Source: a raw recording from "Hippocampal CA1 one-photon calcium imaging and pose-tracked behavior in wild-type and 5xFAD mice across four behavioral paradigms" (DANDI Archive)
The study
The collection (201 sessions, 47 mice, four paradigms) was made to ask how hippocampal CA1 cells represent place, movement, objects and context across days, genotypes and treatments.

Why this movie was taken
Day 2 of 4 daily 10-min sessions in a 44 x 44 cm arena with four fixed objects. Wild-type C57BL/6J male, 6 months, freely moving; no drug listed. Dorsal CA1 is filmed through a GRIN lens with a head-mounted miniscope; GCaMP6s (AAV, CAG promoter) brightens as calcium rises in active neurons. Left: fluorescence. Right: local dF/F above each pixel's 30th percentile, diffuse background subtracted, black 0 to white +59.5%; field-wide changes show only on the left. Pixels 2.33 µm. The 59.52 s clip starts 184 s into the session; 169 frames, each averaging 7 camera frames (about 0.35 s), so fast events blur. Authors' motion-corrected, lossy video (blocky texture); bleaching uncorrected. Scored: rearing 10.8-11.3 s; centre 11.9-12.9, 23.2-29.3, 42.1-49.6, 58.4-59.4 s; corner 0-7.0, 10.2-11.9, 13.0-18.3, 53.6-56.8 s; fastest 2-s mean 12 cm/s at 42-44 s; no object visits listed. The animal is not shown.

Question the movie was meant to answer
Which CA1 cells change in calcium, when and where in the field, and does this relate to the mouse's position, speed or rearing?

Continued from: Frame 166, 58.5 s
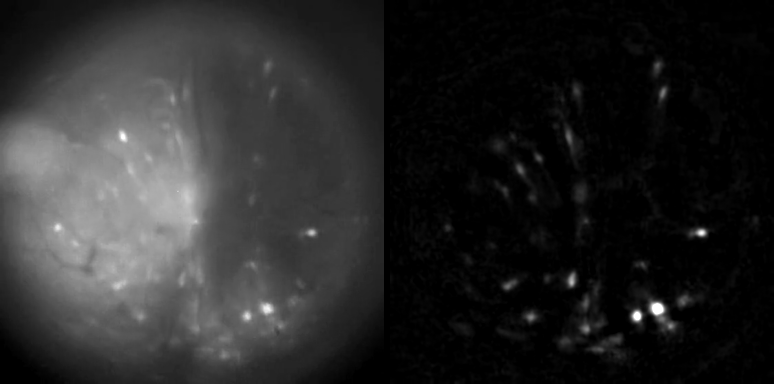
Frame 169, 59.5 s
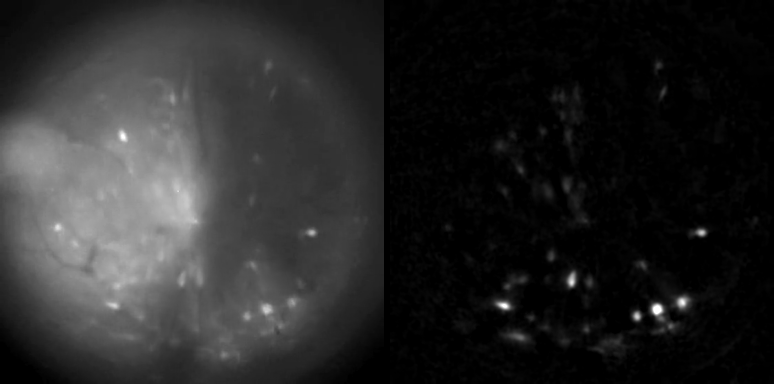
Several neurons of the dim half's lower row stay active together while a new lower-left neuron bursts during the mouse's one-second stay in the centre. In the row, the soma nearest the border loses calcium steadily from 58.5 s, as after a single burst, and the middle one stays strong but shrinks. The cell farther out, which had decayed since its rise at 55.6 s, surges again by 58.8-59.2 s, also in raw fluorescence, as renewed spiking would give. Each stays in place, so bursts in separate neurons are likely. The sites had come up from the border outward at 37-41.5 s, but this time the middle rose first (53.5 s), then the outer (55.6 s), then the inner (57.8 s), so that order is not a fixed sequence and a wave sweeping the row is not supported.

The lower-left soma, near-dark at 58.5 s, climbs by 58.8 s and is strong by 59.2 s, so its rise follows centre entry (58.4 s), while the cell beside it fades. Mid-left and upper border cells dim and blur together, so a focus shift probably adds to this turnover. The clip ends with CA1 activity still turning over; too few visits were sampled to assign place, speed or rearing tuning.

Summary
CA1 pyramidal neurons fire in bursts set by spatial and internal inputs and gated by interneurons. GCaMP6s reports the calcium that enters with spiking, with a fast rise and a decay of seconds. Throughout the clip a sparse, changing set was active, about 5 to 20 of roughly 100 sites at once, and the pattern was largely replaced within about 7 s, even while the mouse sat almost still at 0-6 s. A long neuron with a labelled process dominated at 0-6 s. A border neuron fired strongly at 6.4 and again at 10 s, and a lower-left neighbourhood came up cell by cell by 14.2 s. Touching border somata burst at 18.4-20 s, and two neighbours above them then fired in turn, the second lasting to 30 s. A dim-half cluster fired almost together at 32.6-33.3 s, and cells in its row followed one another at 37-41.5 s. Around the fastest run, border neurons (42-43 s) gave way to two lower-left somata (43.9 s), then to a broader population by 46 s. From 53.5 s activity moved through dim-half, border and lower-left cells, ending in the dim-half row at 59.5 s.

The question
Partly. The movie clearly shows which cells change calcium, where and when: compact bursts recur at the border, lower left and dim-half lower row, often at the same sites, as in the 14.2, 34.0, 43.9 and 59.5 s frames. For behaviour, field-wide fluorescence followed speed (rank correlation about 0.7 here and 0.45-0.73 in three other recordings of moving mice), but the number of active cells here did not (about 0.1). The broad signal may be neuropil activity, blood flow, motion or stray light. Single-cell tuning is not established. Some rises fell near zone changes (18.4, 29.8, 42-44, 53.9 and 58.8 s), but others began before the scored boundary (22.3, 28.7, 41.8, 57.8 s), and strong bursts at 32.6 and 37.9 s came with the mouse by the wall throughout. One lower-left site burst by the wall (30 s) and in the centre (43.6 s). The border burst of 9.9 s began before the only rearing bout, so rearing did not start it. Exact position, more visits and unit-by-unit statistics are needed.

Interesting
1. The dim half's lower row lit outward from the border once, at 37-41.5 s, covering about 150 µm at roughly 40 µm/s in unequal jumps. Later the same sites rose in another order: middle (53.5 s), outer (55.6 s), inner (57.8 s). This favours independent or variably ordered bursts over a fixed sequence, and it is faster than the 5-25 µm/s waves reported after AAV indicator expression in CA1 (PMC11265795). Moderate confidence. Test: compare their order across the full session with shuffled data; faster imaging would separate bursts from a wave.

2. Processes carried calcium with their somata: the long neuron at 0 s, and the border strand that faded before its soma at 43.9 s and returned faintly by 44.6 s. This could reflect dendritic calcium entry and faster clearance. Moderate confidence for a real process in the long neuron, low for clearance. Test: two-photon imaging of soma and dendrite with sparse labelling.

3. A few somata stay bright in raw fluorescence throughout but change slowly, not in abrupt bursts. An upper-left one varies little, while a far-left one rises over about 4-5 s to 53 s and falls over the next 6 s. They may fire tonically, which the 30th-percentile baseline would partly hide, or be overfilled with indicator. The pattern is fairly sure, its cause unknown. Test: interneuron markers, histology for nuclear filling, and a static red reference.

